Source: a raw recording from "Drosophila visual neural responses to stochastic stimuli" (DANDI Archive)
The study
The authors image neurons of the motion-detection circuit in the optic lobe of living fruit flies viewing visual stimuli. They alter ion channel expression in single cell types to ask how input timing relates to the speed tuning of the direction-selective T4 (light edges) and T5 (dark edges) cells.

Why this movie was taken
It is one recording of many, from a female whose label (T4T5_GC6f_Mi4) suggests a genetic control: Mi4 driver, no manipulation. T4 and T5 carry GCaMP6f, brighter when calcium rises; two-photon excitation 930 nm. Left: fluorescence, fixed contrast. Right: dF/F against each pixel's 25th percentile in this clip, from -34% (black) to +460% (white), dim pixels damped. The clip covers 0 to 59.69 s in 195 frames, each averaging 4 raw frames (about 0.31 s at the stated 13 Hz; the series header says 3 Hz, taken to be an error), so faster changes are blurred. It is the first 780 of 12762 raw frames. Stimulus type and times are not stored; scale and orientation are unknown. Frames are smoothed and apparently already motion-corrected, so black margins and jumps may be artefacts; stripes or uniform flicker are probably stray stimulus light. Bleaching is uncorrected.

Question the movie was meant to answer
When, where and how strongly does calcium change in T4 and T5 cells of a control fly during a visual-stimulus session?

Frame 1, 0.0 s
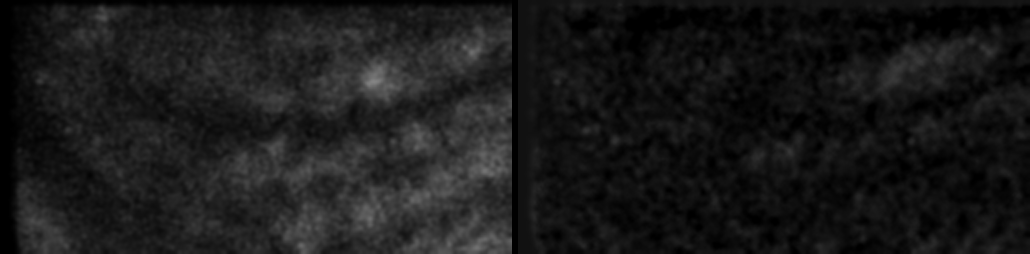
T4 and T5 cells are the first direction-selective neurons in the fly's motion pathway. From other work, T4 dendrites in the medulla combine inputs that signal light edges with different delays, Mi4 among them as a slow, probably inhibitory input, while T5 dendrites in the lobula do the same for dark edges. Each cell fires up its calcium mainly when an edge crosses its small patch of visual space in its preferred direction. Their axons end in four lobula plate layers, one per cardinal direction, each laid out as a map of visual space. GCaMP6f reports that calcium, so the recording asks where and when these cells respond with the Mi4 input apparently left unmanipulated.

The labelled neuropil forms oblique bands split by darker lanes, which are probably lobula plate layers, though the other T4/T5 neuropils cannot be excluded. Most of the population is near its resting calcium, because dF/F is close to zero almost everywhere. One elongated stretch of the upper band is modestly raised, with a fainter patch in the band beneath it. A local subset of processes may therefore already be weakly active, or be recovering from earlier input. The bright spot in raw fluorescence shows little matching dF/F, so it more likely reflects dense or strongly expressing processes than activity.

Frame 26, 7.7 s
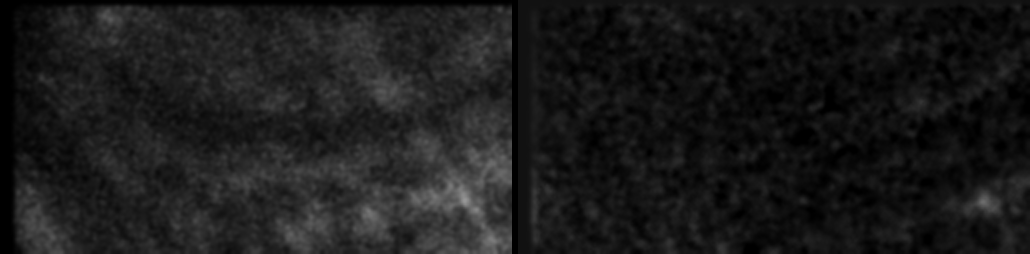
Calcium in the T4/T5 population stays mostly near rest, with small rises appearing in one local group of processes after another. The raised stretch of the upper band first strengthens toward its right end at 0.3-0.9 s (about +170% dF/F at its peak), then has faded by 1.2 s, when a patch in the lowest band is modestly raised instead. Whole-field fluorescence also climbs over the first 0.6 s and then sags for several seconds, so part of this opening rise may be the recording settling. At 3.4 s a compact spot brightens briefly in the lower bands (about +190%), and by 3.7 s a streak further along stands out; a compact spot sits in nearly the same place now, after a weak interval. Brief, scattered rises would fit small groups of cells driven as edges cross their patches of visual space, but without stimulus times spontaneous activity is equally possible.

The current spot is less certain as activity: an oblique streak now crosses the bands, as at 2.5 s, while the layering was crisp at 3.7 and 6.5 s. Probably the brain shifts slightly in depth, bringing different processes into the plane. The early bright spot outlasted the upper-band rise, supporting a structural origin; its dimming now fits such a shift.

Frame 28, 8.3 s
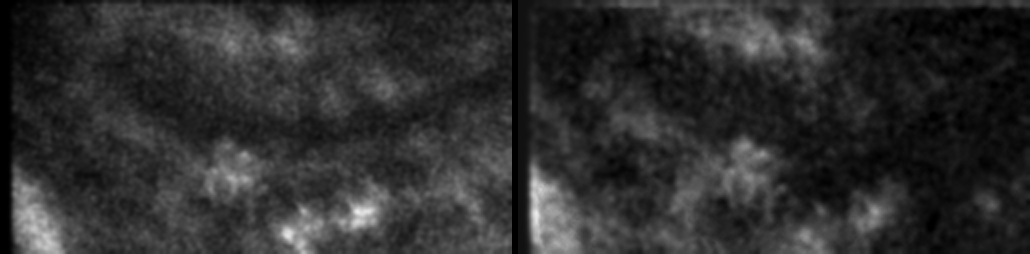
A strong calcium response now spreads through several groups of T4/T5 processes, the first clear multi-band activity in the clip. By 8.0 s calcium has risen in the corner neuropil at the lower left and in a clump in the band beneath the main dark lane. By 8.3 s both persist, the corner is stronger, and a stretch of the upper band and two clumps in the lowest band have joined. The far right of the field stays mostly quiet, so uniform stray light cannot explain these clumps. The dark lane itself, which holds little labelled tissue, also brightens by about half, so scattered fluorescence or a brightening display may add a weak pedestal.

Such a fast, patchy, staggered onset fits visual drive reaching cells with different receptive fields. If the bands are lobula plate layers, cells preferring different directions are active almost together, as a stimulus with several motion directions could cause, but spontaneous activity remains possible. The oblique streak has gone and the layering is back, so a depth shift may contribute, yet these clumps were far weaker in earlier crisp frames. The extreme left rim is less trustworthy.

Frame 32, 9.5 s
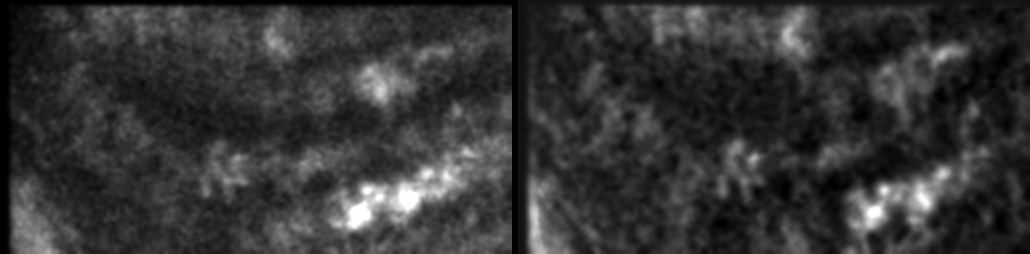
Calcium activity now travels along the bands toward the right of the field, as new T4/T5 processes are recruited while earlier ones recover. In the lowest band, the second clump is brightest around 8.9 s as the first fades. Neighbouring processes further right rise weakly by 9.2 s and strongly by 9.5 s, forming a bright chain. A patch further right beneath the upper band also rises from 8.9 s and extends by 9.5 s, while the lower-left corner and the clump beneath the dark lane weaken.

If these bands are retinotopic lobula plate layers, this shared progression fits a feature sweeping visual space and exciting successive receptive fields. It makes independent spontaneous events less likely, though not excluded. The second clump stays bright as the chain grows, perhaps through continued input or slow calcium and indicator decay. Depth shifts may alter fine spots, but the layering persists, so they probably do not explain the whole advance. Its direction in visual space is unknown.

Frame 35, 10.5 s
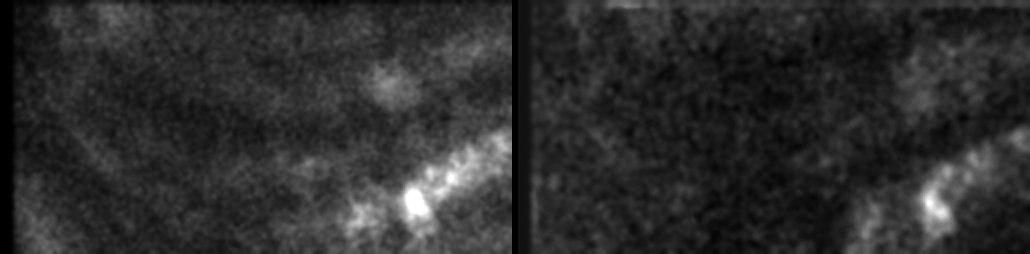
Calcium activity keeps moving along the lowest band, while T4/T5 processes elsewhere return toward rest. The clump that led the chain at 9.5 s fades steadily. The next clump along is strongest around 9.8 to 10.2 s and still bright now, and processes out to the right edge of the field join by 10.2 s and stay raised. Over the same second, the lower-left corner, the upper-band stretch and the clump beneath the dark lane lose most of their signal.

This order of rise and recovery strengthens the case for a stimulus feature crossing successive receptive fields. The lingering clump could reflect continued input or slow calcium clearance and indicator decay. Activity now largely confined to one band might mean that cells of one preferred direction are still driven, but this is a guess.

The patch beneath the upper band also fades by 10.5 s. A faint oblique streak is present on the opposite side of the field, away from the streak seen at 7.7 s; it is too weak to tell early activity from a small depth shift.

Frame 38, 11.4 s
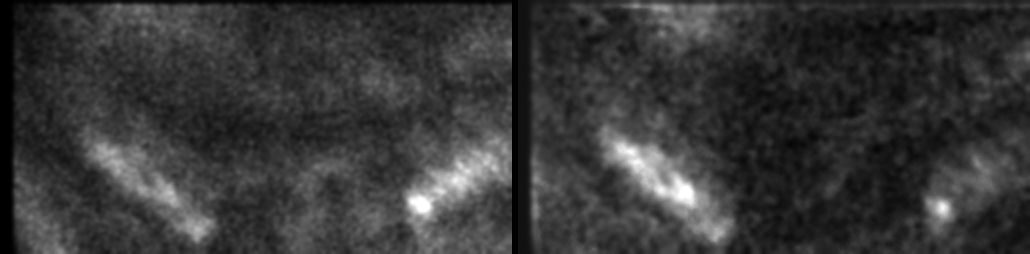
A second group of T4/T5 processes now fires strongly, in an oblique band on the opposite side of the field from the earlier chain, and its calcium rise travels along that band. Calcium rises to about +200% dF/F near the band's upper end at 10.8 s, surges to about +450% there at 11.1 s, then extends by 11.4 s toward the lower edge of the field, where the stretch nearest that edge brightens as the starting stretch weakens. A patch by the upper edge also strengthens by 11.1 s, while dF/F in the earlier chain declines, leaving one bright clump.

This again fits a feature exciting neighbouring receptive fields in turn. The new band could hold cells tuned to another direction or edge polarity, or map another part of visual space, but this is a guess.

The faint streak at 10.5 s lies where this response began, so early activity there is likely. Fine structure looks smeared at 11.4 s, so movement may exaggerate the weakening.

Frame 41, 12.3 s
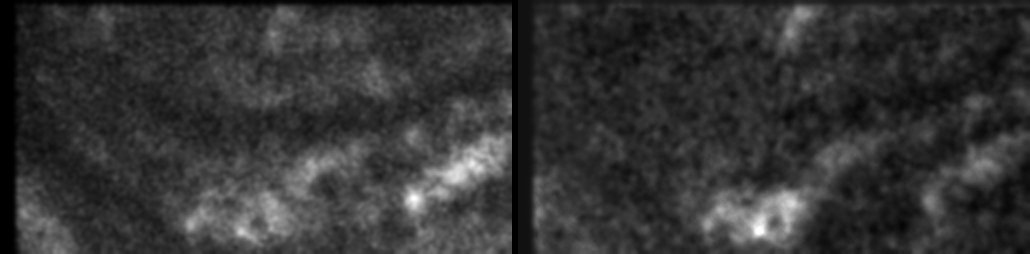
The calcium wave in the second group of T4/T5 processes runs down its band, then turns into neighbouring neuropil. By 11.7 s the starting stretch has largely recovered while processes at the lower end surge. That cluster is fading at 12.0 s, and by 12.3 s activity has moved right into a weaker, patchy group, with a faint streak continuing up the band beneath the dark lane. A patch by the upper edge shifts the same way, though it is weak at 12.0 s.

This parallel advance fits one feature crossing two retinotopic maps. Small frame-to-frame jumps seem too small to explain it. The patchy group lies between the foot of the oblique arm and the first clump of the lowest band, so these two are probably arms of one curved layer, outside the band beneath the dark lane, which is only weakly active. The earlier chain and this wave may therefore belong to the same layer and the same preferred direction.

The starting stretch recovers within about 0.6 s, so GCaMP6f decay alone probably does not explain the clump that lingered in the earlier chain, which is now weakening.

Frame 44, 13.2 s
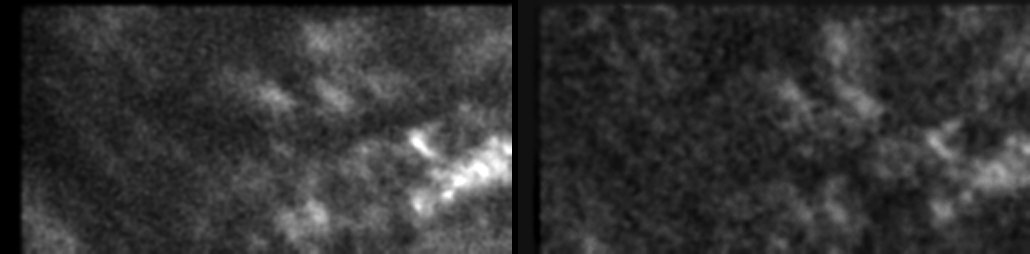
The T4/T5 response moves on again: calcium falls in the lower cluster while groups of processes in the upper band, and then others further right, become active. By 12.6 s the lower cluster has contracted to a few compact clumps. Its activity edges right by 12.9 s and is weak by 13.2 s. Patches in the upper band rise at 12.6 s and peak at 12.9 s as bright, branched shapes, probably individual neurites or axon terminals. By 13.2 s they have largely faded, as a forked process lights up beneath the dark lane and the adjoining stretch of the lowest band strengthens.

The continued rightward order still fits a feature crossing successive receptive fields, with several layers or maps recruited at slightly different times. The upper-band patches are raised across three frames, which supports real calcium activity, but the branches are sharp in only one, so a brief depth shift may have exaggerated their peak and rapid fall.

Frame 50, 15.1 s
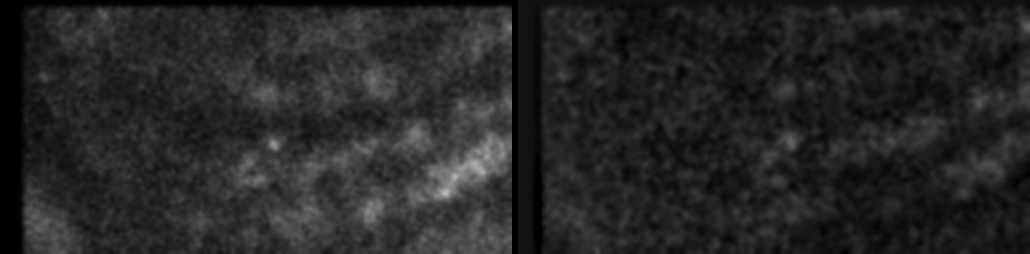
The T4/T5 response builds to a final peak near the right edge of the field, then the population returns almost to rest. Calcium in the forked process beneath the dark lane and in the adjoining stretch of the lowest band climbs until 13.8 s, with neighbouring processes along the upper of these two bands joining from 13.5 s. The upper-band patches and more central clumps have meanwhile largely recovered. The forked process drops sharply by 14.2 s, whereas the lowest band stays raised until 14.5 s and is only faintly active by 15.1 s.

This fits a feature leaving the receptive fields sampled here, or a stimulus ending. The lowest band's slower recovery probably means longer input or slower calcium clearance there. Its right end was also active around 10.2 s, so the same region may have been driven twice, perhaps by successive edges.

The smearing at 14.2 and 14.8 s suggests movement, but signals stay low in the crisper frames that follow, so the recovery looks real.

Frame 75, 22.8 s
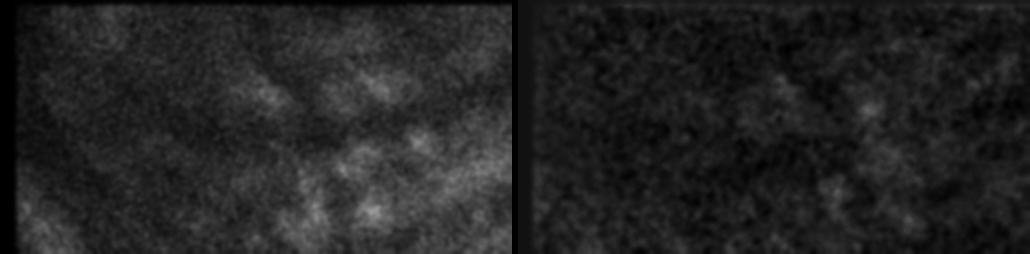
The T4/T5 population rests for most of this interval, then begins a new weak response. Residual activity beneath the dark lane and in the lowest band is gone by 16.3 s, and no group of processes stands out through about 21 s. This rest differs from the one before 8 s: a diffuse pedestal remains, about 15 percentage points of dF/F higher, and it is strongest in dim tissue while the bright neuropil hardly changes. Calcium would brighten labelled neuropil most, so this is probably light from the display, meaning that the screen is now bright but static. In other work, T4 and T5 respond to moving edges rather than to steady light, which would fit the silence. It also sets the activity from 8 to 15 s apart as a discrete episode, making random spontaneous firing a less likely cause.

From 21.8 s patches in the upper band and the lowest band, facing each other across the dark lane, rise together and reach almost +200% dF/F at 22.2-22.5 s before weakening now. They persist for several frames, so a depth shift alone is unlikely. The diffuse light begins to fall at about the same time, so a darkening edge may have started to move, which would favour T5 cells, but this is a guess.

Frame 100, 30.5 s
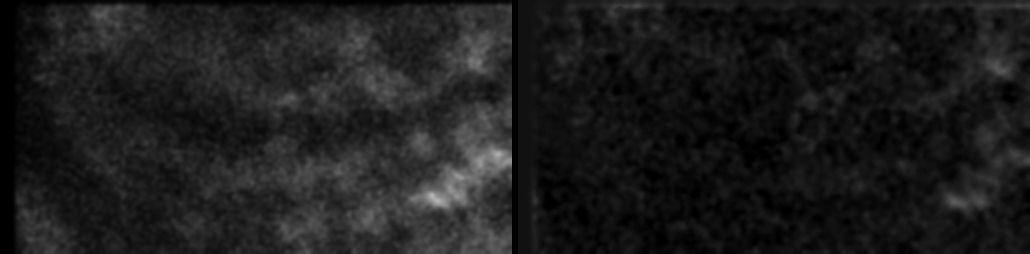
A second strong calcium episode passes through the T4/T5 population, again advancing rightward. At 23.1 s the upper end of the oblique arm lights up with a patch by the upper edge, and by 23.4 s the rise has run down the arm while the edge patch exceeds +350% dF/F. At 24.0 s both groups have moved right, toward the foot of the arm and along the upper edge, and a stretch beneath the dark lane is active. By 24.9-25.2 s the upper band and, most strongly, the lowest band are active further right (about +330%). Weaker activity lies further along the lowest band at 26.8 s, reaches clumps near the right edge by 27.4-28.0 s, and has nearly gone by 29.2 s.

This is the route taken at 11-13 s: the arm, then the lowest band, with a partner along the upper edge. It strengthens the case for a feature crossing retinotopic maps and makes independent spontaneous firing unlikely. The wave descends the arm at about the same pace as before, and only its last stage takes longer. The diffuse light that rose during the first episode falls during this one, so the first was probably a bright edge driving T4 cells and this a dark edge driving T5 cells along a similar path.

The lowest band's right end is modestly raised again at 30.5 s, perhaps from renewed drive or a small depth shift.

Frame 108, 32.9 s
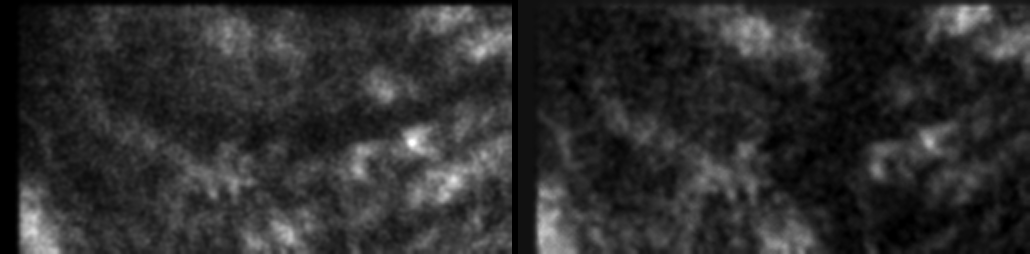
The T4/T5 population launches a third strong calcium episode after about 3 s of near rest. The modest signal at the right end of the lowest band fades by 32.0 s, when only the lower-left corner neuropil begins to rise. By 32.3 s the corner is clearly active and the branched clump beneath the dark lane is joining. By 32.6 s the corner has surged, and the left stretch of the band beneath the lane and patches near the upper edge are active. By 32.9 s the more central of these patches has broadened, and clumps have joined beneath the lane further right and near the lower edge, while the corner stays bright.

The corner was also among the first regions to respond at 8.0 s, and the diffuse background light, low since about 26-28 s, jumps again as it did then, so the display is probably brightening and T4 cells are likely to lead. Unlike the rightward sweeps, however, widely separated regions rise within about 0.6 s. Several moving features, or one long edge crossing many receptive fields at once, could explain this. Smearing at 32.6 s suggests movement, which may have hidden the right-hand clumps' onset, but the response persists in the sharper frame that follows, so it is probably real.

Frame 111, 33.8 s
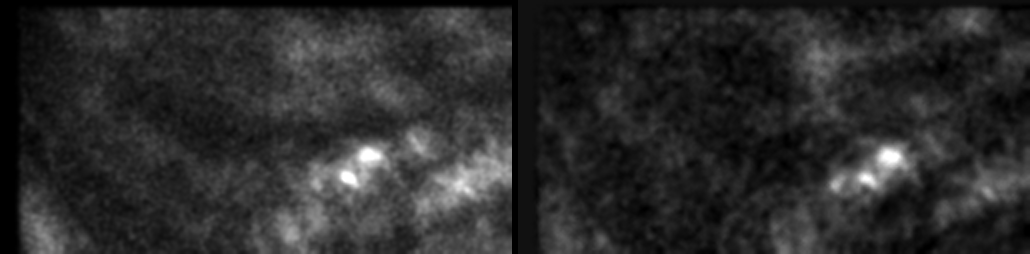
The third calcium episode concentrates into one short chain of T4/T5 processes beneath the dark lane, while most other groups recover. In the chain, the right-hand clump leads at 32.9 s, neighbours to its left join by 33.2 s, and two compact clumps surge at 33.5 s, when a thin attached neurite is visible. By 33.8 s the right-hand clump has largely faded, but those to its left stay bright. The corner and upper-edge patches weaken, and the lowest band stays modestly raised.

This local recruitment runs leftward, opposite to the earlier sweeps, and it occupies the band beneath the lane rather than the lowest band that carried most of those. The left stretch of this band also dims, its far end last. A central upper-edge patch meanwhile shifts rightward. Two features moving in opposite senses, exciting different bands, would fit this better than a repeated sweep. Smearing at 33.8 s may exaggerate the fading, but neighbouring clumps remain sharp, so some recovery is probably real.

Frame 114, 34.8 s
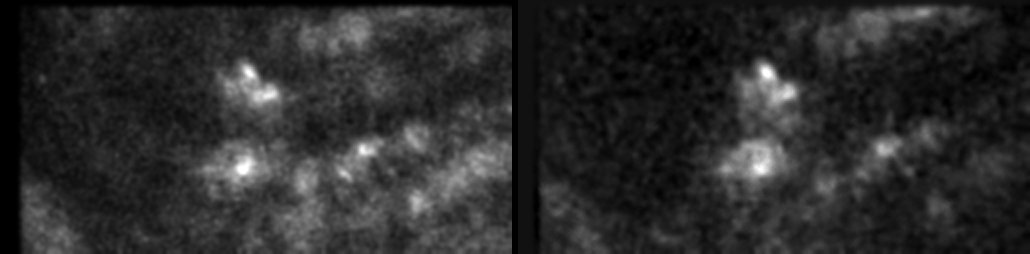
The third calcium episode keeps travelling leftward, now recruiting T4/T5 processes on both sides of the dark lane. Beneath the lane, a row of clumps left of the earlier chain rises at 34.2 s. Its far end surges by 34.5 s and stays bright now, while the chain fades. Across the lane, faint upper-band patches give way to a strong cluster further left at 34.5 s, roughly opposite the one below. It resolves into two compact spots at 34.8 s, probably individual terminals or neurites. Smearing at 34.5 s blurs detail, but both clusters span two frames.

The paired advance fits one feature crossing two aligned retinotopic maps in the reverse direction. It uses the two bands that flank the dark lane, whereas the rightward waves ran mainly through the outer pair, the oblique arm with the lowest band and the strip by the upper edge. A change of band with a change of direction is what lobula plate layers would show, since each receives T4 and T5 axons of one preferred direction (PMC5582866), so that reading gains weight. The outer pair is not silent: patches by the upper edge and in the lowest band flare at 34.2 s, further right than at 33.8 s, so a second feature may be moving the other way.

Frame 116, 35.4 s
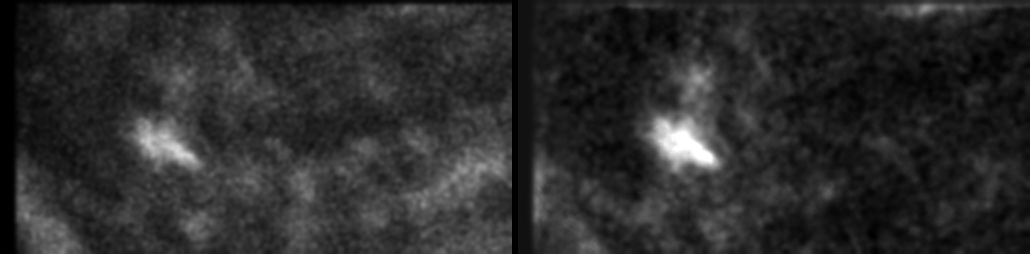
The third calcium episode takes another step leftward and peaks in one small group of T4/T5 processes, while those just behind recover. Beneath the dark lane, the cluster that was bright at 34.8 s has largely faded by 35.1 s, as an oblique patch to its left rises moderately. By 35.4 s that patch surges until its brightest part reaches the top of the displayed dF/F range, so many neighbouring processes are probably active together and the true peak may be higher. Across the lane, the two spots blur and dim at 35.1 s, then give way to a weaker patch further left. The right-hand chain also returns close to rest.

This continued pairing strengthens the case for one feature crossing two aligned retinotopic maps. The advance far exceeds the small frame drift, though softer detail at 35.4 s may exaggerate some fading. The patch runs parallel to the oblique arm that fired at 11.4 s but lies clearly inside it, offset by about ten times the usual frame drift. It therefore belongs to the band beneath the lane, and the rightward and leftward waves occupy neighbouring layers even here. A separate streak persists along the upper edge, so other inputs may also be active.

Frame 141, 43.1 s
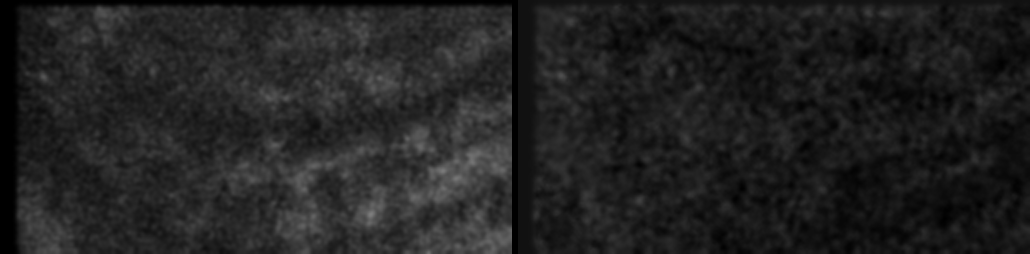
The third calcium episode ends and the T4/T5 population returns to rest. The group of processes inside the oblique arm is still strongly active at 35.7 s but falls steeply by 36.0 s, as does its partner across the dark lane. Activity then takes a last step into the upper-left corner at 36.0-36.3 s (nearly +280% dF/F in a small spot). A short chain beneath the lane further right flares briefly at 36.9-37.2 s, where the leftward wave had begun. From about 38 s only scattered faint spots appear, at 38.5-39.4 s, and from 40 s none stands out.

The steep fall within about 0.6 s implies that drive stopped and calcium was cleared quickly. It supports the earlier view that the clump lingering around 10 s needed more than GCaMP6f decay. The banded neuropil stays visible, so a depth shift is an unlikely sole cause.

This quiet spell resembles the one after 15 s in its background too: a diffuse pedestal remains, raised most in dim tissue and not in the brightest neuropil, as light from a bright display would leave. The cells are thus probably silent under a steady bright scene, with no edge moving across the sampled receptive fields.

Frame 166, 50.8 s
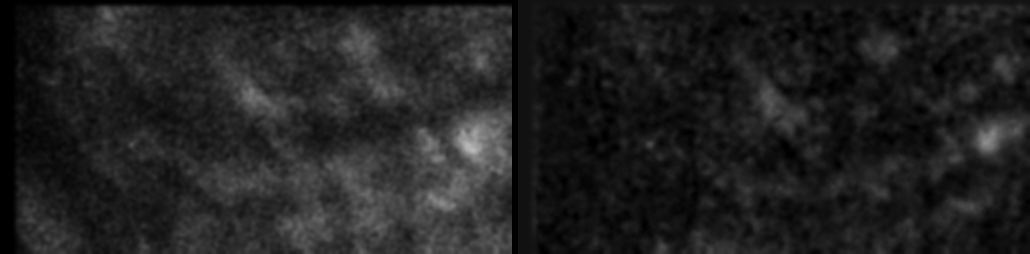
A fourth strong calcium episode crosses the T4/T5 population, this time leftward, as in the later part of the third. After near rest through 44.9 s, the right ends of the upper and lowest bands become active at 45.5 s. By 46.8 s a forked process in the central upper band is very bright, joined across the dark lane by a thin active bridge to clusters beneath, while the upper band further right remains active. The wave then continues left in the upper band and in the band beneath the lane at 47.1-47.7 s, and reaches a branched cluster in the upper-left corner at 48.0-48.3 s (about +400%), when the central group is near rest.

This order fits a feature crossing retinotopic maps, and it again favours the two bands flanking the lane, as the leftward wave of the third episode did; the oblique arm hardly responds. The bridge suggests that neurites physically link the aligned bands, as axons crossing one lobula plate layer to reach another could. The diffuse light falls away late in the episode and just after it, so this was probably a dark edge driving T5 cells.

Fine fibres at the lower left at 48.3 s may partly reflect a depth shift. Activity is weak by 49.5 s, but a right-edge clump reaches nearly +300% at 50.5 s and is still raised now, with faint upper-band patches, perhaps from renewed drive.

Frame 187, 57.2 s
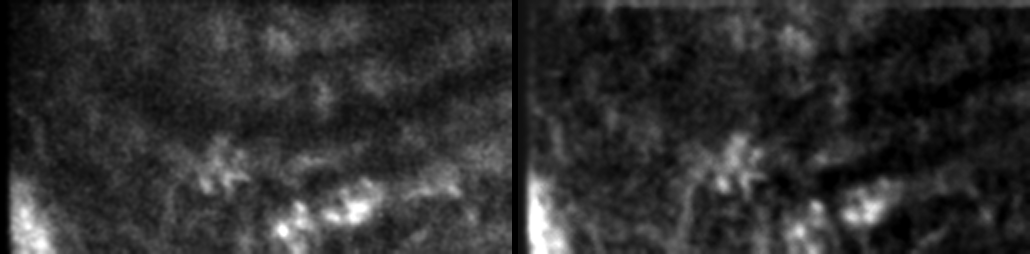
The T4/T5 population returns to rest, then launches a fifth strong calcium episode in widely separated processes. The right-edge clump fades by 52.9 s without developing into a larger response, so renewed drive there was at most brief. Only faint spots follow, dF/F is at its lowest by 55.1 s, and the diffuse background is low again, so the display is probably dark. One clump near the right end of the lowest band is modestly raised at 56.0 s. The lower-left corner leads at 56.6 s and surges by 56.9 s, when diffuse activity beneath the dark lane and along the lower edge joins. By 57.2 s a branched cluster beneath the lane, two lowest-band clumps and weaker upper-band patches are active as well. The cluster's fine branches and thin descending process are probably neurites or terminals.

This pattern closely resembles 8.3 s. The corner's surges near 8, 32.3 and 56.9 s are about 24.5 s apart, and each comes as the background light steps up. That suggests a recurring brightening stimulus rather than spontaneous firing, although the first and third episodes later diverged. The field margin shifts slightly, but the corner's raw fluorescence also rises strongly, favouring real activity.

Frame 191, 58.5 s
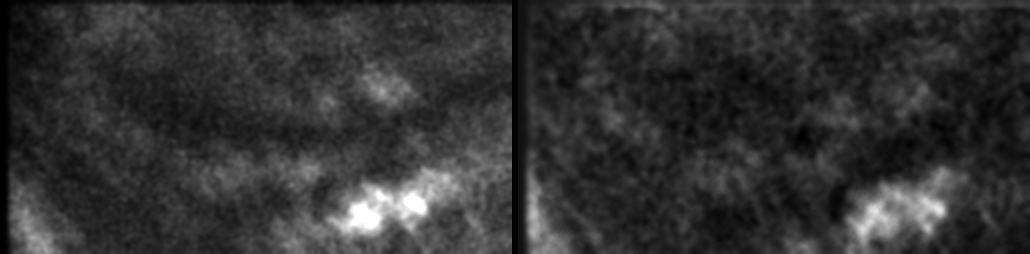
The fifth calcium episode now sweeps rightward along the lowest band, while the T4/T5 processes that started it recover. The lower-left corner declines steadily, and the branched cluster beneath the dark lane holds until 57.8 s, then is close to rest by 58.5 s. In the lowest band, the first clump fades by 58.2 s as the second surges and processes just to its right join it. Both are still bright at 58.5 s, and a patch across the lane is weakly raised.

The same order ran from 8.3 to 9.5 s, about 49 s earlier and at nearly the same pace. Such a close repeat makes spontaneous firing unlikely and suggests that one moving feature returned. The corner surges every 24.5 s, but the leftward sweeps came only between 33 and 49 s, so a sequence with a full period of about 49 s fits best: a bright and a dark edge one way, then a bright and a dark edge the other. Only its start has been seen twice here. Sharper focus at 58.2 s may exaggerate the surge, but raw fluorescence stays high afterwards.

